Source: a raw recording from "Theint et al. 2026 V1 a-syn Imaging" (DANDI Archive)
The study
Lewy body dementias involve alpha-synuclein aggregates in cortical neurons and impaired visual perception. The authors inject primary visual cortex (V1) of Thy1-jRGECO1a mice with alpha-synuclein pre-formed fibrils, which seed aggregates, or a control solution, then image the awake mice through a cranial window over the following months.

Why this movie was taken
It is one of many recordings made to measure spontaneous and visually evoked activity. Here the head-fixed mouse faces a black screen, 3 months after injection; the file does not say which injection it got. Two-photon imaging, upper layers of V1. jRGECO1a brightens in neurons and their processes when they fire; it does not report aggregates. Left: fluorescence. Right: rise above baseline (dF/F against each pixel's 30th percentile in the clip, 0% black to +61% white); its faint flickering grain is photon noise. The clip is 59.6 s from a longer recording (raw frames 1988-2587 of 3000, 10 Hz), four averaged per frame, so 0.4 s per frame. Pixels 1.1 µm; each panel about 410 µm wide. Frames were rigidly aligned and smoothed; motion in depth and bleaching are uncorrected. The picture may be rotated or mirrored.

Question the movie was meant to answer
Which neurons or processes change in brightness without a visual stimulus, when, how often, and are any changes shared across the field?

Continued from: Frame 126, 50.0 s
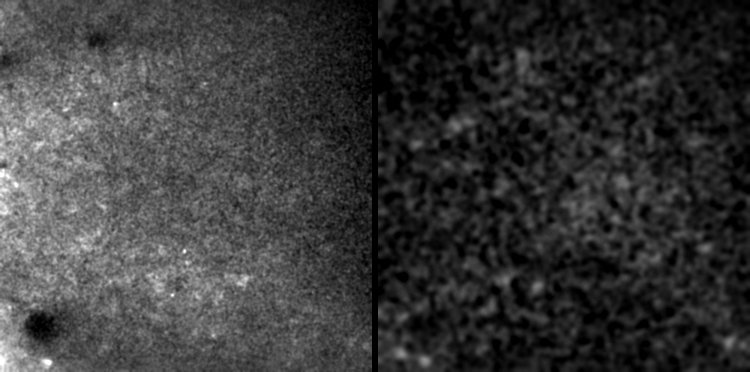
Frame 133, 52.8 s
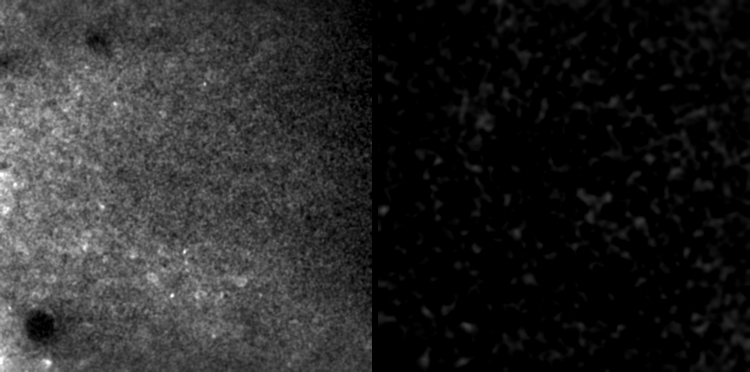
The neuropil makes its largest fast swings of this stretch, while only a few neurons show credible firing. The lift spreads and peaks at 50.8 s, about 10% above its low baseline, without a somatic volley. It collapses by 51.2 s, is back by 52.0 s and falls below baseline almost everywhere by 52.8 s. Quick reversals might suggest movement in depth, but fine puncta and several lower rings stay sharp from 50.8 to 52.8 s, so the plane hardly moved. The sensor is fast enough to follow such changes, and shared calcium in dendrites and axons, perhaps arousal-linked, is the better explanation.

A soma in the lower-right cluster, about 12 µm below the one active at 44.0 s, rises modestly at 51.2 s against that fall. It was already in view beforehand, so a few spikes are plausible. At 52.0 s a left-side soma about 95 µm above the large lower vessel flares, building from 51.6 s and nearly gone by 52.4 s. It is the second member of the pair from 38.4-38.8 s. A neighbour about 17 µm away was weakly raised at 50.8 s, but it lies on the opposite side from the first member, which stays silent, so the neuron evidently also fires without that partner.

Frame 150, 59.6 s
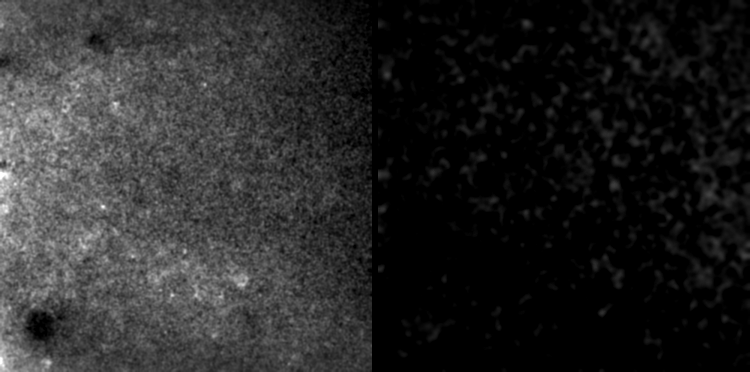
The left-edge neuron about 135 µm above the large lower vessel fires again, in one of its longest bouts. Its signal is up at 54.0 s, dips at 54.8 s, stays near its peak from 55.6 to 57.2 s and has fallen by 57.6 s. A signal held at one place while other sources come and go fits repeated spikes, and after its bouts near 17.6, 21.6, 43 and 48 s it looks like a cell that bursts repeatedly without stimulus. The third member of the former trio is bright with it at 55.6 and 56.8 s, but not at 56.0-56.4 s. A soma about 90 µm above it flares at 56.0-56.4 s amid raised neuropil, and a distant neuron about 260 µm right of the vessel at 56.4-56.8 s.

From 54.4 to 57.6 s most frames are blurred and fine puncta lose up to a third of their contrast, so here the brain probably did move, and the third cell's on-off pattern may be refocusing.

With focus recovering, the ring about 175 µm right of the vessel builds at 57.6 s and peaks at 58.0 s, and a soma about 60 µm right of the vessel fires at 58.0-58.8 s. By 59.6 s almost all dF/F is low.

Overall, the clip supports sparse, mostly staggered firing with occasional local overlap, on top of neuropil changes shared across the field.

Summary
Excitatory neurons in upper V1 keep firing without a visual stimulus, presumably driven by recurrent, thalamic and arousal-related input. Spikes admit calcium, and jRGECO1a brightens the soma until that calcium clears; half the signal goes in about 0.1-0.2 s once spikes stop (PMC6181368). At 0.0 s three somata are clearly active while other rings rest. Brief bursts then move among scattered neurons, for example at 3.2, 9.2, 30.4, 34.8 and 40.4 s, and many are repeats by the same cells. A left-edge neuron has the longest bouts, near 17.6-20.0, 21.2-22.8, 42.4-44.8, 48.0-48.4 and 54.0-57.2 s. Firing overlaps most at 18.4-18.8 s, in six or seven somata, and at 42.8-44.0 s, when three left-side neurons rise together and then decline separately. The neuropil swings between about 5% below and 11% above its low baseline, often within 0.4-0.8 s. Fine puncta usually stay sharp through these swings, so shared calcium is likelier than movement in depth. Movement is credible near 16.8, 42.4 and 54.4-57.6 s. By 59.6 s almost all dF/F is low.

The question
Largely answered for somata, partly for the neuropil. Scattered somata brighten without a stimulus, usually one or a few at a time and for about 0.4-2 s, up to about 3 s in the left-edge neuron. The most active cells have about four or five bouts each in the minute: the lowest starting cell (0.0, 3.2, 4.4, 34.8 s), the leftmost starting cell (0.0, 1.6, 15.6, 28.4, 31.6 s), the rings about 180 µm up and right (4.8, 9.2, 26.0, 30.4 s) and about 175 µm right (18.4, 29.6, 38.8, 40.4, 58.0 s) of the large vessel, and the left-edge neuron. Changes are shared across the field: upper and lower neuropil rise and fall together (correlation 0.81), and more somata tend to be active when it is raised (correlation 0.35, more than time-shifted traces give). In the 15 sharpest neuropil drops the puncta keep their contrast on average, and similar swings occur in three other recordings, two from this mouse; one of those needed almost no alignment. That argues against depth shifts as the main cause, but small shifts and blood-volume changes are not excluded. No process fires convincingly alone. One animal with unknown injection cannot show an alpha-synuclein effect.

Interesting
First, a few neurons burst repeatedly, and the left-edge neuron does so for unequal durations. They could be unusually excitable or receive strong local input. I am fairly sure of the bouts, not the cause. Longer recordings with targeted electrophysiology, then phospho-synuclein staining of the same cells, would test this.

Second, local partnerships look flexible. The left-edge neuron shares bouts with a neighbour about 35 µm away at 18 and 43 s, but not at 48 or 56 s. A cell about 75 µm away joins it at 43 s and perhaps at 56 s, but tends to brighten when focus slips. Shared input with variable recruitment could explain this; confidence is moderate for the first pair, low for the second. Fast volumetric imaging would help.

Third, several puncta about 4 µm across stay bright in the same places throughout and barely follow the neuropil. They may be unresponsive sensor trapped in lysosomes, known for jRGECO1a (PMC4846379) and seen in these Thy1 lines (PMC6181368), or lipofuscin. Their persistence is fairly certain, their identity a guess. Emission spectra, unlabelled littermates and LAMP1 staining would separate these options.

